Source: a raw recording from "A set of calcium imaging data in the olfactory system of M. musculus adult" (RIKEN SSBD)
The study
Two-photon GCaMP imaging in living adult mice of olfactory sensory neurons and of mitral/tufted cell dendrites in olfactory bulb glomeruli, under controlled nasal airflow. Series vary airflow rate, odor, dilution, and periodic versus continuous airflow.

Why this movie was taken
It is one trial of a concentration series with guaiacol- and acetophenone-containing mixtures. The mouse is tracheotomized, with artificial sniffing at one cycle per 0.6 s (inferred). GCaMP3 reports calcium, in mitral/tufted dendrites (inferred). The odor is a mixture containing guaiacol, 1:2700 (from the file label; proportions unknown). Both panels show the same 509 x 24 µm strip, 0.66 µm per pixel, enlarged 3x. Top: gray fluorescence, fixed contrast, lightly smoothed. Bottom: dF/F against the mean of 48-53 s, blurred 4 µm: black no change, red +30%, yellow +80%, white +150% or more, blue -25%, cyan -50%; larger changes clip. There are 207 frames, 0.106 s apart, each the mean of 3 scans, covering 48.0-69.8 s of a 73 s recording. Stimulus times are not recorded; onset near 55 s is inferred from sampled trials of the series, and the end is unknown. There is no motion or bleaching correction and detector offset is not subtracted, so movement or drift can mimic dF/F changes. No glomerulus is labelled.

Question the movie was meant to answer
Does calcium along this strip change around odor presentation, where, in which direction and for how long, and does any signal follow the sniff cycle?

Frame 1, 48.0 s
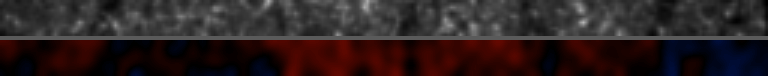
In a mouse olfactory bulb glomerulus, the axons of sensory neurons that share one odorant receptor converge on the apical dendritic tufts of mitral and tufted cells, the bulb's output neurons. Odor makes those axons release glutamate, which depolarizes the tufts and lets calcium in. Periglomerular and short-axon cells provide inhibition that can hold a glomerulus down or cut its response short. GCaMP3, presumably in the tufts here, reports that calcium, smoothed by the sensor's slow kinetics over several hundred milliseconds. With the trachea cut, a pump sets nasal airflow, so any rhythm in the input should follow the imposed 0.6 s cycle. The trial asks which tufts a guaiacol-containing mixture excites or suppresses.

No odor is expected yet, and the tufts appear to be at rest with some ongoing activity. Resting GCaMP3 gives a fine, patchy neuropil texture with darker gaps, perhaps vessels, somata or glomerular borders. Calcium signal in the middle stretch sits modestly above its baseline mean, by about 5-10%, while one end sits just below. This could be spontaneous or airflow-driven activity, since in other work airflow alone can drive sensory neurons and projection neurons [PMC12506969], but a slight tissue shift could look the same, and one frame cannot show a rhythm.

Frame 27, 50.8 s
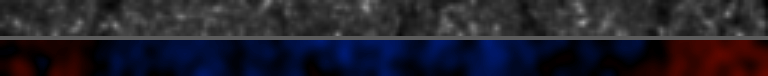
Before any expected odor, the tufts are not simply resting: their calcium swings above and below baseline about once every 0.6 s, matching the imposed airflow cycle. The middle tufts peak near 48.5, 49.1, 49.7 and 50.3 s and sink between these peaks, each swing only about 10% either way. So regular a rhythm fits sniff-paced input, probably from mechanosensitive sensory axons, with local inhibition shaping its timing.

The tufts at one end run about 0.10-0.15 s ahead of the middle, up to a quarter of a cycle. That lead explains why they are low when the middle is high at 48.0 and 49.8 s, and high when it is low at 50.8 s. The group beside them barely takes part, swinging by only 2-3%. Changes in timing and strength fall near the darker gaps, suggesting separate glomeruli with their own sniff phase and airflow sensitivity; glomerulus-specific airflow rhythms are known from other work [PMC12506969]. The neuropil hardly moves sideways, which argues against drift, but pulsatile axial movement could still contribute.

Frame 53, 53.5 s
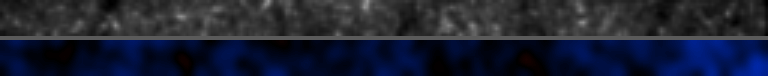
Before the expected odor, the tufts continue their small swings through about four and a half more imposed sniffs, with no change in period. The middle tufts peak near 50.9, 51.5, 52.1 and 52.7 s, again by about 10%, and nearly the whole strip is low together at 51.2 and 53.0 s. This steadiness strengthens the case for airflow pacing over spontaneous firing.

The end tufts keep their lead of 0.10-0.15 s: they are already rising at 51.9 s, while the middle is still low, and already falling at 52.1 s as the middle peaks. Glomeruli probably differ in when their sensory input arrives and how quickly local inhibition curtails it. Such fast falls are steep for GCaMP3, so pulsatile movement may add to them. No sustained rise or suppression has appeared.

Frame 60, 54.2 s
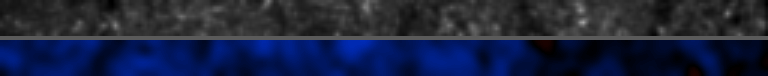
The tufts complete another airflow-paced cycle here, and its internal order is clear. Calcium signal is low along the strip at 53.6 s. The end tufts rise first, at 53.7 s, while the middle stays low. At 53.9 s the middle tufts rise as the end ones fade, and by 54.1 s nearly all are low again. At 54.2 s the end tufts are back near baseline ahead of the middle, apparently starting the next cycle. This supports their lead of 0.10-0.15 s.

One group about 75 µm wide, bounded by darker gaps, rises most, by about 12%, and outlasts most of its neighbours at 54.0 s. That width and those sharp borders suit a single glomerulus, probably one with stronger airflow-driven sensory input. The strip-wide fall within about 0.2 s remains fast for GCaMP3, so axial movement may contribute a shared component. No sustained odor response has appeared.

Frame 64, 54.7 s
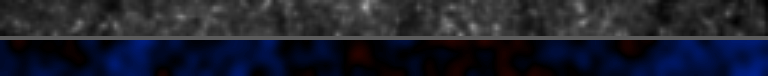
The tufts run through a further airflow-paced cycle, and neighbouring groups now separate into a sequence. The end tufts lead again, rising at 54.3 s, about 0.6 s after their previous rise. At 54.5 s the group about 75 µm wide rises, apparently the strong one of the last cycle, together with tufts at the opposite end. The group beside it, across a darker gap, is still clearly low at 54.3 s and only rises above baseline at 54.6 s, as the leading end fades. By 54.7 s the leading end is below baseline while parts of the middle linger near it.

Borders at the gaps and timing that differs between neighbours favour separate glomeruli, each with its own sniff phase, probably set by sensory input timing and local inhibition. One uniform tissue movement would not easily produce this order, though it could still add to the rapid falls. Rises stay within about 12% and subside with the cycle, so no odor response is evident yet.

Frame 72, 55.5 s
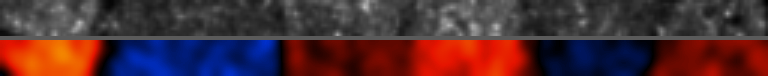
The odor's first excitation has probably reached the bulb: between 55.4 and 55.5 s, calcium jumps in two separate tuft groups beyond any earlier airflow swing. The group at the end opposite the usual leader climbs to about 45% above baseline, and the strong group to about 30%, where airflow never lifted either beyond about 12%. Both brighten in place and stop sharply at the darker gaps, as expected if each is a glomerulus whose receptor binds a mixture component, with newly arriving glutamate depolarizing its tufts. This timing matches the inferred onset.

One ordinary cycle came first: low at 54.8 s, both ends and the strong group rising at 55.0 s, the middle joining at 55.1 s, most low again by 55.4 s. The jump arrives at about the next expected rise, so odor input appears to ride on the inhalation. The smaller rises of the leading end and of the strong group's neighbour, 10-15%, could be airflow alone. Two other groups sit below baseline. The wider of them, beside the first responders, is 12% low, only just past its airflow trough, so odor-evoked suppression is not yet shown.

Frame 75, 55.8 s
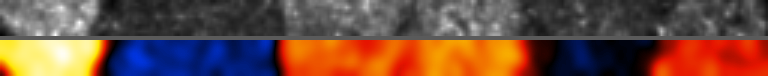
The odor response is now strong and has recruited more glomeruli, each with its own strength and timing. Calcium in the first-responding end tufts climbs from about 45% to about 115% above baseline. The strong group reaches about 55%, and its neighbour across the narrow dark gap jumps from near 10% to 35% between 55.5 and 55.6 s, then levels off near 45%. The usual leading end rises more slowly, to about 30%, now above its earlier airflow swings. Probably receptors with different affinities for the mixture deliver unequal glutamate drive, with the weaker or later inputs needing longer to depolarize their tufts.

The wide group between the first responders and the strong group's neighbour stays about 13% below baseline, although its next airflow rise was due near 55.7 s. This hints at suppression, perhaps through periglomerular or short-axon cells or through reduced sensory input, but needs another cycle. The second low group stays within about 5% of baseline. Opposite signs across sharp, stationary borders make tissue movement an unlikely main cause.

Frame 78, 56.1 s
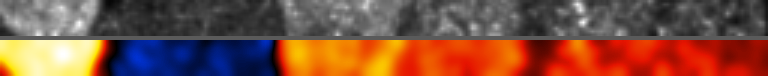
A late glomerulus has now joined the odor response: the tufts that had stayed near baseline sit near zero at 56.0 s, then leap to about 30%, and nearly 50% in places, within a single frame, brightening in place along almost their whole width. So abrupt and shared a rise suggests the tufts fired together as a burst, perhaps once glutamate drive crossed threshold or local inhibition lifted. It comes about 0.6 s, or one imposed sniff, after the first responders, so it may have needed a second odor inhalation, though a late phase within the sniff is also possible. These tufts had barely followed airflow before the odor, so they went from almost no input to strong drive.

Timing elsewhere stays independent. The first responders hold near 125%. The strong group is already declining, from about 55% to 40%, while its neighbour is still climbing, to nearly 60%; two glomeruli separated by one narrow gap thus follow different courses. The leading end also declines, to about 25%. GCaMP3's slow decay probably helps bridge sniffs in the strongest tufts. The wide group has now stayed 11-14% below baseline for about a full cycle without its usual rise, strengthening the case for odor-evoked suppression.

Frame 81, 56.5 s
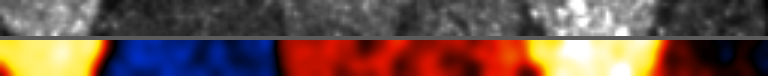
The late glomerulus has gone from last recruited to the strongest response along the strip. Calcium in its tufts climbs from about 30% above baseline to 80% at 56.3 s and 120-130% by 56.5 s, reaching about 150% in places. The rise stops at a sharp edge beside the leading end, whose tufts meanwhile fall back almost to baseline. Late recruitment therefore need not mean weak drive. Odor input may have been delayed, or inhibition may have held these tufts down before they fired, with recurrent excitation perhaps amplifying the burst. In other work, the glutamate reaching some glomeruli itself builds up over successive inhalations [PMC8059884], so the delay need not arise in the tufts.

The strong group keeps sagging, from about 40% to 25%, and its neighbour falls further, from nearly 60% to about 25%, probably as sniff-driven input wanes, although inhibition from the newly active glomerulus could help. The first responders still hold above 100% but have begun to decline. The wide group makes only a faint rise at 56.25 s, when its airflow peak is due, and never leaves its low level: it is suppressed or has lost most of its drive, but not all of its rhythm.

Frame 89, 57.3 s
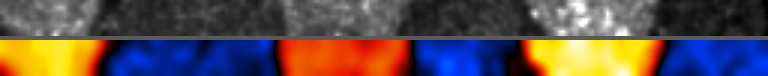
The network now sorts the glomeruli into three sustained excitatory responses, with the others below baseline. The strong group, among the first to respond, drops out: it falls steadily from about 25% above baseline, crosses zero at 56.9 s and is 16% low by 57.3 s. The leading end falls just as far instead of making the airflow rise due near 56.8 s. Both are now lower than any airflow trough before the odor, and neither shows a sniff rhythm. Their excitation was thus brief, probably cut off by periglomerular or short-axon inhibition or by failing sensory input; in other work, calcium suppression in these tufts almost always came with less glutamate reaching them [PMC8059884]. The wide group stays low.

The strong group's neighbour follows the sniff instead: calcium rises to about 50% at 56.8 s, dips below 20% at 57.1 s and returns to about 40% by 57.3 s. Its rebound beside a fully active late glomerulus argues that lateral inhibition had not caused its sag at 56.5 s. The late glomerulus also follows the sniff, with larger swings, from about 100% at 56.7 s to 140% at 57.0 s and back to 100%. The first responders decline from 110% to about 75%, perhaps through adaptation.

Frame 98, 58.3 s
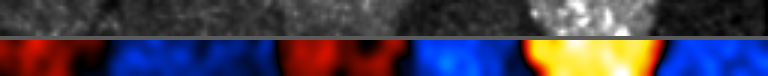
The excited glomeruli now part ways, which points to local control more than simple odor loss. Calcium in the first responders falls from about 75% above baseline to 15% in a second, pausing near 45% at 57.6-57.7 s. The strong group's neighbour still rebounds on every sniff, so odor drive probably continues and the first responders' own input is adapting or being inhibited; earlier washout of one component is also possible.

The strong group's neighbour and the late glomerulus follow the sniff nearly in antiphase. The neighbour drops to about 13% at 57.7 s, recovers to 37% by 57.9 s and sinks again by 58.3 s. The late one peaks near 125% at 57.6 s, dips to about 75% at 57.9 s, then climbs back to about 100%. Before the odor both had peaked within 0.1 s of each other. The neighbour now peaks about 0.15 s earlier in the airflow cycle than it did then, and the late glomerulus about 0.15 s later, so odor has shifted their firing phases in opposite directions. Shared movement cannot easily explain that; different input latencies or inhibition could.

The strong group and the leading end sink a little further, to about 23% low, without any rhythm through another full cycle, favouring sustained suppression over ordinary troughs. The wide group stays low too.

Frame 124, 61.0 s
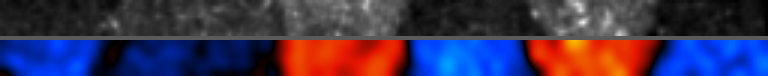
The first responders pass from excitation into apparent suppression. Calcium in their tufts falls from about 15% above baseline to slightly below it by 58.7 s, then sits 15-20% low from 59.2 s onward with no sniff rhythm at all. Decaying odor excitation alone should return them to their airflow-driven baseline. Going below it suggests that local inhibition builds up, or that their sensory axons have adapted so deeply that airflow no longer drives them either.

Odor is probably still present, because the strong group's neighbour keeps its full rhythm: it peaks at 32-36% on each of five successive sniffs and drops to 5-10% between them, hardly weakening. The late glomerulus stays roughly in antiphase, its peaks slipping from about 100% to just under 80% and its troughs from about 60% to 40%, consistent with slow adaptation. The strong group and the leading end remain suppressed and without rhythm, the strong group deepening to about 30% low. The wide group rises slightly on each sniff, from about 14% to 8% below baseline, and may be easing.

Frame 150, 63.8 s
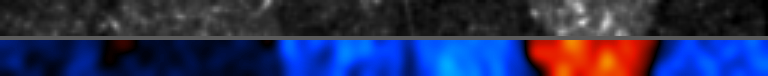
The strong group's neighbour abruptly drops out of the odor response. Calcium in its tufts falls from about 35% above baseline at 61.0 s to near zero at 61.4 s, is almost 20% low by 62.0 s and settles about 25% low. No rise appears at any later sniff in this stretch, so it has lost its rhythm as well as its excitation. The simplest explanation is that odor delivery ended around 61 s. Strong local inhibition or adaptation remains possible, since the first responders had collapsed earlier.

The late glomerulus outlasts it, still rising on every sniff but to lower peaks, from about 75% at 61.2 s to 40% at 63.7 s. Residual odor, or recurrent excitation among its tufts, could sustain it.

Elsewhere suppression begins to lift: the wide group's sniff-paced peaks reach baseline at 62.8 s and pass it by 8% at 63.4 s. The first responders, flat until now, make a first small rise near 62.9 s and a larger one to about 7% above baseline at 63.4 s, one sniff later, as if airflow drive is resuming. The strong group and the leading end remain 25-33% low and flat, so recovery is also glomerulus-specific.

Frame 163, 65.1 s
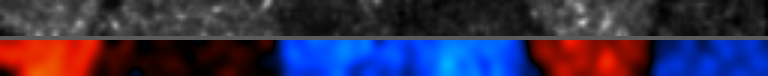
The first responders regain their drive, and the wide group beside them comes out of suppression. Calcium in the first responders goes from about 8% below baseline to 20% above it by 64.0 s, dips to zero, rises to 30% at 64.6 s, dips again and reaches about 35% at 65.1 s. The wide group makes smaller rises, to about 10% at 64.1 and 64.6 s, with returns to baseline or slightly below at 64.4 and 64.9 s. This spacing fits sniff-paced input resuming. The first responders' growing peaks exceed their earlier airflow swings, so inhibition lifting or sensory axons recovering from adaptation has probably left their tufts more excitable, although renewed or residual odor cannot be excluded.

The late glomerulus still ripples, between about 20% and 40%, its rhythm intact; it dips at 64.0, 64.6 and 65.1 s just as the first responders rise, which argues against shared movement. The leading end regains a faint sniff rhythm, its rises growing from a trace at 64.0 s to about 18% low at 65.1 s, while it otherwise stays about 25% low. The strong group and its neighbour stay 28-33% low with no rhythm. Their suppression thus outlasts that of the wide group, pointing to local rather than bulb-wide recovery.

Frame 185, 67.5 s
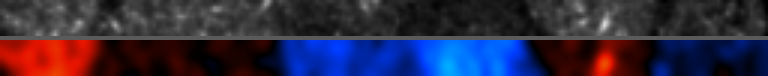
The tufts keep recovering, and airflow rhythm now returns to more of the suppressed ones. The first responders swing on every sniff from troughs of 10-20% above baseline to peaks that grow from about 40% at 65.8 s to 50% at 67.0 s, still beyond their pre-odor range, which favours lasting extra excitability or residual odor. The wide group rises with them, by 15-20%. The strong group's neighbour starts to follow the sniff again at 65.9 s; it is low by only about 10% at 67.0 s and deepens again by 67.5 s, so sniff-paced input is probably breaking through fading inhibition. At matched phases, the leading end also eases, from about 18% low to 5%. The strong group alone stays about 33% low with no rhythm.

The late glomerulus peaks out of phase with the first responders and decays to about 5-10%, except at one spot roughly 10 µm wide that stays near 30-40%. That may be a single cell's dendrite still firing, though the spot's changing shape allows for slight movement.

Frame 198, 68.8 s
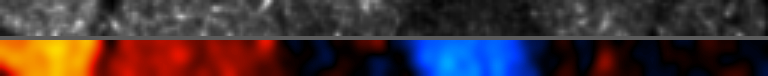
Airflow-paced activity now returns to most suppressed tufts, leaving the strong group as the one clear holdout. Its neighbour rises on successive sniffs to about 5% below baseline at 67.7 and 68.4 s and reaches baseline by 68.8 s, with lows of about 15% between. Inhibition there is probably fading enough for sensory input to get through. The leading end comes back to baseline at 68.1 and 68.7 s, each about 0.2 s before the neighbour's next peak, so its pre-odor lead has returned.

The first responders still build, their peaks growing from about 50% to just over 60% at 68.8 s, with the wide group rising alongside to 20%. This growth so late fits persistent excitability better than odor washing out.

The late glomerulus settles near baseline, and its bright spot fades to about 15%, so that firing is probably subsiding. The strong group stays about 33% low and rhythmless beside recovering tufts, favouring local inhibition or lost sensory input. A local focus shift is less likely, since the neuropil on either side stays in register, but cannot be fully excluded.

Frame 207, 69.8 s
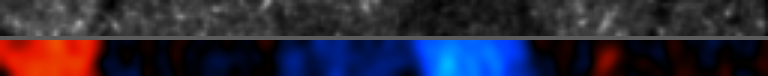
By the end of the movie the airflow rhythm is back in every group except the strong one. Calcium in the first responders dips to about 30% above baseline at 69.2 s, returns to about 67% at 69.4 s and falls again by 69.8 s, a full cycle of about 0.6 s. Their peaks are still creeping up, whereas the wide group's peak, about 15%, is slightly lower than the last, so the extra excitability is confined to the first responders.

The leading end rises 10% above baseline at 69.4 s, and the strong group's neighbour edges above baseline at 69.5 s, so both have regained their drive and their order. The late glomerulus ripples weakly near baseline; its bright spot persists at about 15%.

The strong group stays about 33% low and rhythmless, almost thirteen seconds after it fell below baseline. Lasting inhibition or lost sensory input is likely, though a local focus shift is not fully excluded. The mixture thus left lasting aftereffects that differ between glomeruli.

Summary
Each glomerulus pools the axons of sensory neurons carrying one receptor. Glutamate from these axons raises calcium in mitral/tufted tufts, and local interneurons limit or suppress that excitation. Before odor, airflow probably drove swings of about 10% every 0.6 s, with neighbouring groups offset by up to 0.15 s (48.0-55.4 s).

From 55.4-55.5 s one end group and the strong group rose, joined by the strong group's neighbour and the leading end, while the wide group settled 10-15% low. At 56.1 s a late glomerulus jumped, reaching 130-140% by 57.0 s. The strong group and the leading end were soon suppressed and lost their rhythm (56.7-57.3 s). The first responders peaked near 125% and were suppressed by 59.2 s. The strong group's neighbour followed the sniff until about 61 s, then fell silent, and the late one decayed until about 68 s.

By 69.8 s the first responders were back at a raised level and rhythm had returned to every group, the neighbour included, except the strong group, which stayed about 33% low.

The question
Partly answered. Calcium clearly changes around the inferred odor onset, in both directions and in sharply bounded groups. The frame at 56.5 s shows excitation beside suppression, absent at 54.7 s. Excitation lasted just over 1 s in the strong group and the leading end, 3 s in the first responders, 6 s in the strong group's neighbour and about 12 s in the late glomerulus. Suppression lasted about 4 s in the first responders, 7 s in the wide group and, in the strong group, almost 13 s to the end. Signals follow the sniff before odor, during it (56.5-61.0 s) and afterwards (63.4-69.8 s). During odor the neighbour peaked about 0.15 s earlier in the cycle than before, and the late glomerulus about 0.15 s later.

Two acetophenone-mixture trials of the same field show the same groups, the same phase shifts, and the neighbour stopping again near 61 s, so an odor offset about then is likely. Stimulus times, an airflow trace and repeats of this mixture are missing. True latency and the contribution of guaiacol therefore remain unknown, and axial movement may add to the small changes.

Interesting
First, the late glomerulus started about one sniff after the others, yet became the strongest. Its tufts may burst together once input crosses threshold or inhibition lifts, or their glutamate input may itself build up over inhalations, as seen elsewhere [PMC8059884]. In the two acetophenone-mixture trials it is again late, by about 0.8 s, but much weaker, so the delay is repeatable and the strength differs between mixtures; the mechanism is a guess. Imaging the sensory axons too would separate late input from bulb circuitry.

Second, the first responders went from excitation to suppression, then returned with sniff-paced peaks growing to about 67%, far above their pre-odor swings. This could be rebound excitability, recovery from adaptation or residual odor. I am confident of the sequence, not the cause. Measuring odor with a photoionization detector and adding blank-air trials would test it.

Third, the strong group, among the first excited, fell below baseline within 1.5 s and stayed low and rhythmless for almost 13 s, while its immediate neighbour kept following the sniff, fell silent and recovered. The same group goes flat to the end in the two other trials too, so a chance focus shift is unlikely. Prolonged inhibition or lost sensory input could explain it; in other work, suppressed tuft calcium almost always came with reduced glutamate [PMC8059884]. Imaging glutamate and sensory axons there, with GABA receptors blocked, would distinguish them.

